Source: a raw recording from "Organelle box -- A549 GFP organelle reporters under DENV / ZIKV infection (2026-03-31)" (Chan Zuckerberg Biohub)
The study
Live human lung adenocarcinoma cells (A549), with one GFP-tagged organelle marker per well, were filmed in 3D on a spinning-disk confocal in two uninfected wells, a Dengue-infected well and a Zika-infected well. Six markers were used across the collection.

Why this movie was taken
It is one field of uninfected control well A5, one of 18 uninfected fields with this marker (wells A5 and B5), for comparison with nine Dengue and nine Zika fields. Left panel: GFP-tagged CLTA, a marker for clathrin-coated vesicles, as a maximum projection that may not span the cells' whole depth; gamma 0.7, fixed contrast, brightest parts can saturate. Right panel: label-free phase of the same field, one plane, reconstructed from brightfield. There is no nuclear, membrane or infection channel in the movie. Scale 0.352 µm per pixel. Only 4 frames, at 0, 6, 12 and 18 h after the first frame, so cells can move, divide or detach unseen between frames. Bleaching, drift and focus are not corrected. Fields of one well may overlap and are not independent replicates. The field was not chosen for any event and may be uneventful.

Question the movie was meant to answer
In cells given no virus, how do the CLTA signal and its distribution, and the cells' shape, number and arrangement, compare across the four time points, and does anything change?

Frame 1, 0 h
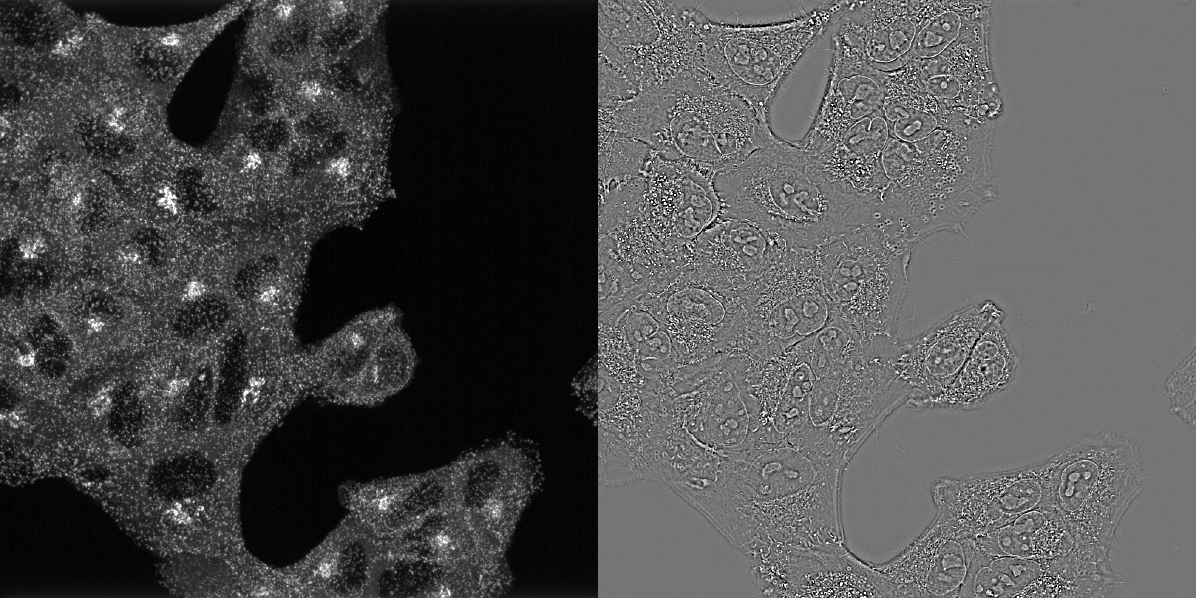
These A549 cells, a lung adenocarcinoma line with epithelial character, carry clathrin at two kinds of site. Clathrin light chain A binds the heavy chain in three-legged triskelia, which assemble into coats that bud vesicles from the plasma membrane and from the trans-Golgi network and endosomes. The fine CLTA puncta scattered across every cell are probably mostly plasma-membrane pits and vesicles plus some endosomes. The bright cluster beside most nuclei fits trans-Golgi and recycling-endosome coats, and the haze between puncta probably includes unassembled clathrin. Nuclei exclude the marker; puncta over them probably lie on membrane above or below, merged by the projection.

The cells form a cohesive island with open substrate to spread into. Its smooth, concave free margins suggest edges under tension, while other margins are ragged and thin, as in spreading cells. Two closely apposed cells project from the edge, with CLTA along their contact; they could be recent daughters, but no division has been seen. Phase shows prominent nucleoli in intact nuclei, mostly smooth ovals with a few grooved or notched, and no obvious rounded mitotic or dying cells.

In other work, dengue and Zika viruses commonly enter through clathrin-mediated endocytosis [PMC2592694, PMC6500006], though one dengue-3 strain enters Vero cells without it [PMC4607419]. This uninfected field sets the baseline: how much CLTA distribution and cell arrangement change over 18 h without virus.

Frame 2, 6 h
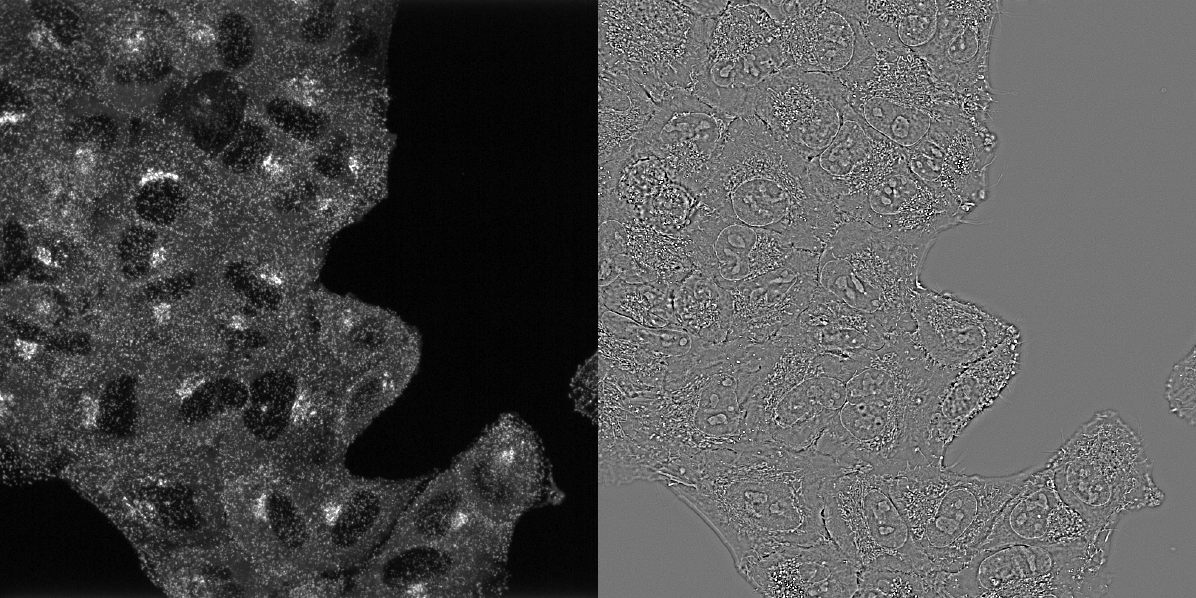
The A549 island has closed ranks, with its cells spreading mainly into the recesses of its outline. The elongated gap near the top has closed, and the deep lower bay has retreated by roughly 30-40 µm, while the straight upper edge facing open substrate has not advanced. Concave margins can fill by lamellipodial crawling, contractile actin cables or both; six-hour sampling cannot separate these. A CLTA-poor cell, with its own nucleus and perinuclear granules in phase, now sits about where the gap was; a dim strip bordered the gap at 0 h, so it may be a neighbour that spread in.

The two projecting cells have broadened and joined the sheet along a wide front. Their shared contact persists, and both now have a juxtanuclear CLTA cluster. This fits post-mitotic flattening, but ordinary spreading would look similar. Well inside the sheet, a thick granular cell has become a compact two-lobed body. It could be a new pair of daughters or one raised cell; no mitotic figure is visible.

Clathrin organization has largely held through this rearrangement: puncta still cover most cells and most juxtanuclear clusters persist. One cluster forms a crescent against its nucleus. In RPE1 cells the Golgi spreads along the nuclear envelope during S and G2 and is compact in G1 [PMC7290758], so such shapes may partly reflect cell-cycle stage. A few clusters look more diffuse, which could be cell height or focus rather than altered trafficking.

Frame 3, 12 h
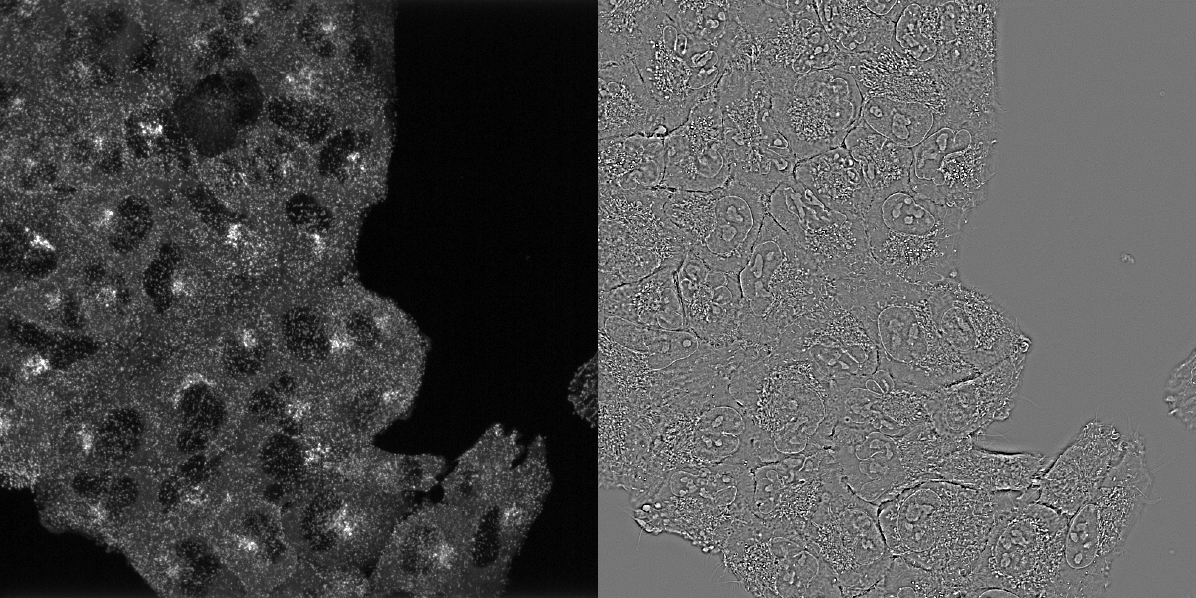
The A549 sheet keeps filling its recesses while many of its nuclei fold, and it is loosening at one corner. The upper and lower bays on the open side have each moved forward by roughly 10 µm, and cells along the lower left margin have pushed outward by up to about 17 µm. The straight upper edge again barely advances. The former projecting pair can still be followed by its shared contact. In the projecting lower group, slits have opened where a thin bridge meets its neighbours, and the rounded tip has become ragged prongs. This fits junctions giving way under tension while cells pull apart, with trailing retraction fibres or uneven protrusion at the rim.

In phase, several nuclei that would earlier have been smooth ovals in this sheet are now clefted or lobed, often around the granular perinuclear zone. In other epithelial lines, nuclear folds increase with cell density and are thought to take up spare envelope as nuclei round up [PMC13650492]; crowding would fit here but is unproven. Cells have shifted enough that many cannot be matched confidently. Nuclei look more numerous in the lower sheet, but a lobed nucleus can cast several CLTA-poor shadows, and movement or division could also contribute; no mitotic cell is evident.

CLTA still forms surface-wide puncta and juxtanuclear clusters. The earlier crescent is no longer evident, while another now caps a nucleus lower down, so cluster shape varies without virus. Sharper cell borders in phase may simply reflect focus.

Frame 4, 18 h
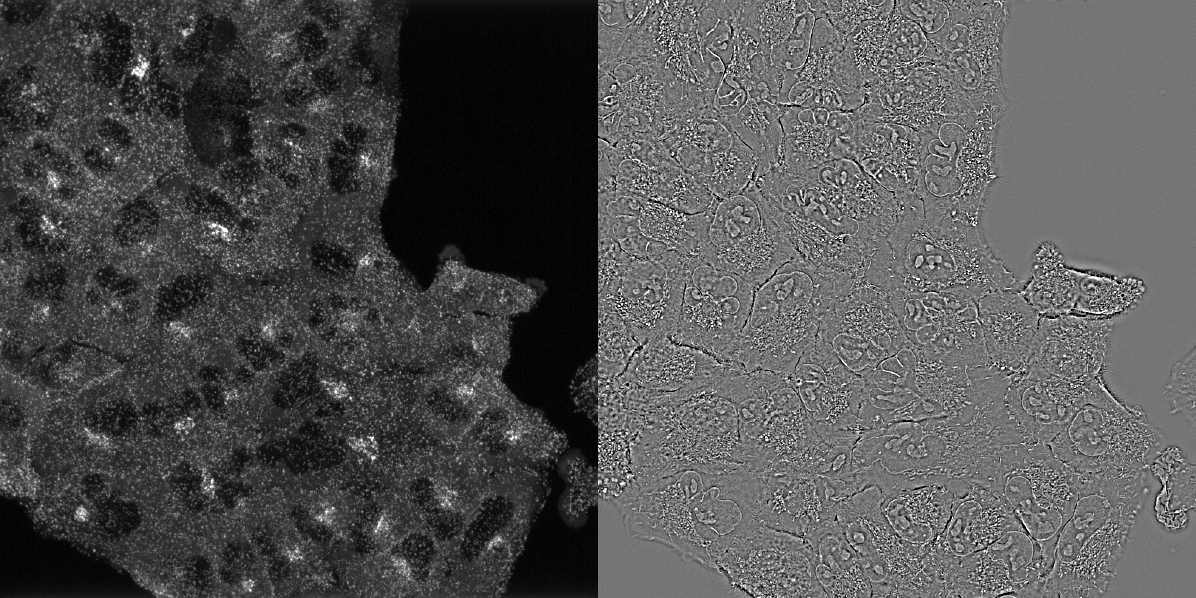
The A549 sheet has resealed its loosened corner and filled most of the lower bay. The slits and ragged prongs seen at 12 h are gone, so that loosening was temporary rather than lasting detachment. The margin between the former projections has moved outward by roughly 30-50 µm, farthest at the bottom of the bay, while the straight upper edge gained only about 2 µm. Crawling, cell rearrangement and added cells could all contribute.

Nuclear folding is now conspicuous across the sheet: some nuclei carry several rounded lobes arranged around a juxtanuclear CLTA cluster. Lobed nuclei also occur in other uninfected fields, so they need not mean infection. Crowding or cytoskeletal forces could shape them, but no marker here reports either.

A compact, apparently paired unit projects from the advancing edge, with faint CLTA clusters on both sides and blebs at its ends. It could be recently divided daughters re-spreading, but poorly attached or stressed cells can also bleb. The blebs carry haze with few puncta, as expected if membrane has lifted from the cortex and filled with cytosol. Another blebbing body lies at the lower right; its fate is unclear.

Elsewhere, CLTA remains in surface-wide puncta and variable juxtanuclear clusters. Its mean signal is about 17% below that at 0 h, but other uninfected fields fell by 15-20%, so bleaching or a culture-wide change is likelier than a local loss of coats. Over 18 h without virus, clathrin organization is broadly stable while cell and nuclear arrangement change substantially.

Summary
These A549 cells keep their clathrin organization while spreading collectively. CLTA-bearing coats probably sort cargo at the plasma membrane, giving surface-wide puncta, and at trans-Golgi and endosomal membranes, giving juxtanuclear clusters. Both populations persist at every time point, although the frames cannot show individual coats forming or uncoating.

At 0 h the cells form a cohesive island with deep recesses, an elongated internal gap and a projecting pair. By 6 h the gap has closed, the lower bay has retreated and the pair has flattened into the sheet. At 12 h the bays keep filling while slits and ragged prongs open in the lower corner, suggesting local contact loss under tension, and many nuclei have become clefted or lobed. By 18 h that corner has resealed and nuclear lobing is conspicuous. Cells cover about 58, 66, 70 and 78% of the field at the four times. Crawling, flattening and division could all contribute. A compact, blebbing pair now projects from the margin, either re-spreading daughters or stressed cells.

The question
This movie answers it partly. All four frames show CLTA in surface puncta and juxtanuclear clusters, with cluster shape varying, notably the crescents at 6 and 12 h, but no sustained, sheet-wide redistribution. Mean CLTA signal falls about 17% over 18 h; three other uninfected fields fall 15-20%, so this is shared and could be bleaching or a culture-wide change. Arrangement clearly changes: recesses fill from 0 to 6 h, one corner loosens at 12 h, and it reseals by 18 h. Cell shapes range from flat and spread to compact and blebbing, and nuclei go from mostly smooth ovals to often lobed. Visible nuclei rise from roughly 30 to between 45 and 50 by eye, though lobes and overlap make this uncertain and division cannot be separated from movement into the field. Six-hour gaps hide vesicle dynamics. One field cannot set the control range or establish a virus effect.

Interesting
1. Nuclei become folded and lobed by 12 and 18 h, often around the perinuclear granules and CLTA cluster. Other uninfected fields contain such nuclei too. In other epithelial lines nuclear folds increase with density, and disrupting actin, but not microtubules, induces them [PMC13650492]. The change is clear, the cause uncertain. Lamin and actin labelling at different densities could test crowding.

2. A rounded region in the upper sheet is dim and poor in puncta from 6 to 18 h, at about 40% of the sheet's typical CLTA signal. Phase shows a nucleus and perinuclear granules there each time, so a cell with low expression is likely; fewer coats or a surface outside the projected depth remain possible. That it is one persistent cell is moderately likely. Full z-stacks, heavy-chain staining and transferrin uptake would distinguish these.

3. Recesses fill by tens of micrometres while the straight upper edge gains only about 2 µm in 18 h, and the visible part of a separate cell at the right margin stays nearly still. Edge curvature may favour closure through actin cables or directed crawling; other epithelia use cables at concave edges and crawling at convex ones [PMC12527913]. The pattern is clear, the mechanism uncertain. Patterned edges, actin imaging and myosin inhibition could test it.

4. At 18 h, some dark contact lines in phase coincide with thin CLTA-poor lines, so they may be real clefts rather than only focus effects. I am moderately sure of the match, less sure of its cause. E-cadherin and membrane labelling with faster imaging could show whether contacts open and reseal.

